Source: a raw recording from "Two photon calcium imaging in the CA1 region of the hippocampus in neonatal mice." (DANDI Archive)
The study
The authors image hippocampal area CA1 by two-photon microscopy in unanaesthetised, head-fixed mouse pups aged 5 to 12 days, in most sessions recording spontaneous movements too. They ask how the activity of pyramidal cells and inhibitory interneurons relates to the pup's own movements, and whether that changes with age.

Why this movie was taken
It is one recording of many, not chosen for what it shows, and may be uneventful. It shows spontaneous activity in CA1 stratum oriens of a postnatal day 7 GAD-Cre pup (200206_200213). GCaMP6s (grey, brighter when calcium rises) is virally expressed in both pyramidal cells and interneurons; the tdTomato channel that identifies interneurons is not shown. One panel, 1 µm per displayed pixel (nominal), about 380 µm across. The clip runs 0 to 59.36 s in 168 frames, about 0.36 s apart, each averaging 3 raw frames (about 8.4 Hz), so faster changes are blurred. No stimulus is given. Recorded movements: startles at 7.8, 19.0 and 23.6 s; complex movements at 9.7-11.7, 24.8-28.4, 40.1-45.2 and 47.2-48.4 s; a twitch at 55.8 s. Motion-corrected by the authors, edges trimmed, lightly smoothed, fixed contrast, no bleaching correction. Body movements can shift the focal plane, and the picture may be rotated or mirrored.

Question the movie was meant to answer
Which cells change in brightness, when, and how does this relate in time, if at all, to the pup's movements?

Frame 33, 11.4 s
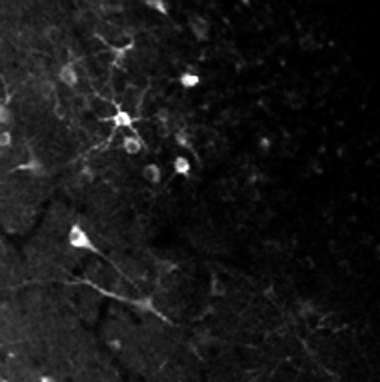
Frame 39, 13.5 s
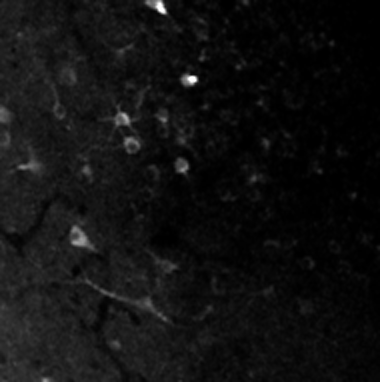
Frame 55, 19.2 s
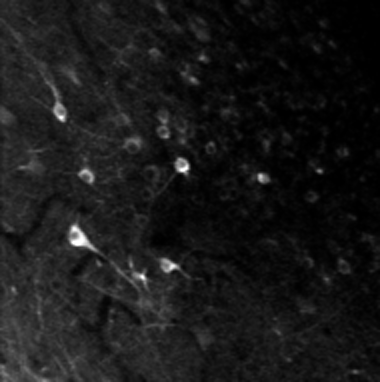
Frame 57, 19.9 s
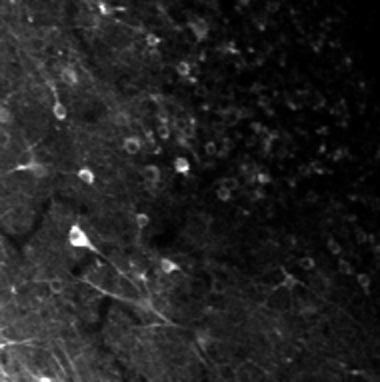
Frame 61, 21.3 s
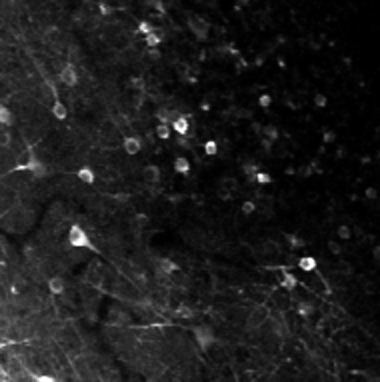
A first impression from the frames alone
Tissue displacement appears before scored movements and also accompanies the movement-free bursts. Seen: tissue smears at 9.2 s, about 0.5 s before the complex movement scored at 9.7 s, though after the 7.8 s startle. The plane has already shifted by 18.5 s, about 0.5 s before the 19.0 s startle, and by 24.5 s, before the 24.8 s movement. The two bursts with no scored movement nearby also coincide with plane changes: multipolar dendrites vanish and the tapering cell's dendrite emerges at 32.3-33.1 s, and a branched cell appears toward the field's upper corner by 54.0 s. The picture is steadier in quiet stretches such as 13.5-16.7 and 49-52 s. Inference: small unscored movements, late scoring or a clock offset could make activity look as if it precedes movement. This weakens the notes' claim that bursts begin before, or without, movement.

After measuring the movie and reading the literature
Newly lit cells mistaken for tissue shifts
In this baby-mouse hippocampus movie, three of five reported tissue shifts look like cells lighting up over blood vessels that did not detectably move, one shift is real but follows a startle, and one is undecided; shifts in depth could not be calibrated.

Missing tests come first: there was no z-stack, tdTomato channel, raw motion offsets or behaviour video, so depth changes could not be calibrated.

The first reader proposed that tissue moves before scored movements and during bursts with no scored movement. With a calcium indicator, a cell that lights up resembles a cell brought into focus. I therefore used dark blood vessels and local block displacement.

Of five cited times, one is confirmed. Upper tissue smears at 8.9-9.6 s, with displacement of 1.0-1.7 px against a threshold of 0.67. It follows a startle by 1.1 s, so continued movement or late marking could explain it (untested). The vessel pattern itself is then no worse than its brightness predicts.

Three of five are not confirmed. At 18.5 s a branched cell lights up over unchanged vessels, and tissue moves only at 19.2 s, after the 19.0 s startle. At 32-33 and 53-54 s displacement stays below threshold and vessels persist. Corrected for brightness, vessel similarity is normal at all three (z +0.2, +1.4, -0.1), but falls to mean z -4.0 and -2.9 in two scored movements. Against this reading, displacement at 32.0 s is 0.65 px, a vessel step at 32.3 s exceeds the quiet 95th percentile, and a landmark dims at 53 s.

The fifth, 24.5 s, is undecided: displacement is below threshold, but a landmark brightens, and the 23.6 s startle came first.

Timing evidence is mixed but mostly against a clock offset. No isolated event of five in this movie shows early displacement; across all six movies it is 3 of 33, all marginal and in one pup. Vessel jumps above the quiet maximum align with two of three startles. Block displacement, however, first crosses threshold 1.09 s after the 7.8 s startle.

A still image does not prove a still pup. The 55.8 s twitch and 47.2 s movement produced no threshold crossing, and another pup had a large unscored displacement. What is rejected is the evidence offered, not every hidden movement. Movement-free activity is not established either: the mean rise before movement is at chance here, and the rise after is clear, as the source reports for P5-8.

Averaging three raw frames can blur brief motion, and prior motion correction hides lateral shift. The nearest opened work, PMC7318612, already describes axial motion imitating activity and vessels as the remedy. What remains is a correction to how this clip was read.

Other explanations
1. Clock offset of 0.5 s or more: about 7%. Against: in the main movie 0 of 5 isolated events have early displacement; vessel jumps above the quiet maximum fall within one frame of 2 of 3 startles (7.8 and 19.0 s), and the third (23.8 s, 0.37 px) only equals it. For: block displacement puts the first crossing after the 7.8 s startle 1.09 s late, and 2 of 8 events in all are early.
2. Small unscored movements during the 32-33 and 53 s bursts that do not move the brain: about 35%, untested. The 55.8 s twitch and 47.2 s movement did not cross threshold either, and other5 shows that displacement can go unscored. This does not rescue the claim that displacement was seen.
3. A real plane shift at one or more of 18.5, 32-33 or 53 s: about 15%, because depth is uncalibrated.
4. Late marking at 9.7 s rather than a prolonged startle: about 50%, undecidable without the video. Other3's 3 marginal early crossings of 11 isolated events are compatible with late marking or weak preceding movement.
5. Plane change at 24.5 s caused by the 23.6 s startle: about 40%.

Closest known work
Nearest opened: PMC7318612 (passages). Same: axial motion can imitate activity, and vessels serve as the activity-independent marker. Differs: dye-filled vessels, calibrated z, synapses in visual cortex during locomotion. What is left as new is only the application to this clip, with unlabelled vessels and no z calibration.
PMC9363116 (source, passages opened): CA1 activity follows movement at P5-8; no displacement-lead analysis in the passages read.
PMC11082381 (passages opened): states early sharp waves are triggered by myoclonic movements; no image motion.
PMC7438055 (passages opened): X and Y movement can affect inferred activity; not timed against behaviour.
PMC10217913 (abstract only): somatosensory-evoked early sharp waves.

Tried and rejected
A two-template plane index jumped at its template edges: overfitted, discarded. Bright landmarks vary with activity and were not used as proof. Raw vessel similarity falls with brightness, so it was replaced by a fit to 77 non-movement frames outside the tested episodes (slope -0.0052 per unit, SD 0.0145). A high-frequency noise index dipped at 8.9, 10.3 and 44.4 s only; supportive but weak. Single-vessel contrast was noisy, and several vessels lost contrast when the field brightened. Display and averaging: each frame averages 3 raw frames, so movement shorter than about 0.36 s is blurred and smearing can be inflated or hidden; author motion correction removes lateral shift, so residual displacement underestimates movement; fixed contrast makes active cells seem to appear from nothing, which probably caused the first reading. A 59 s excerpt gives few events.

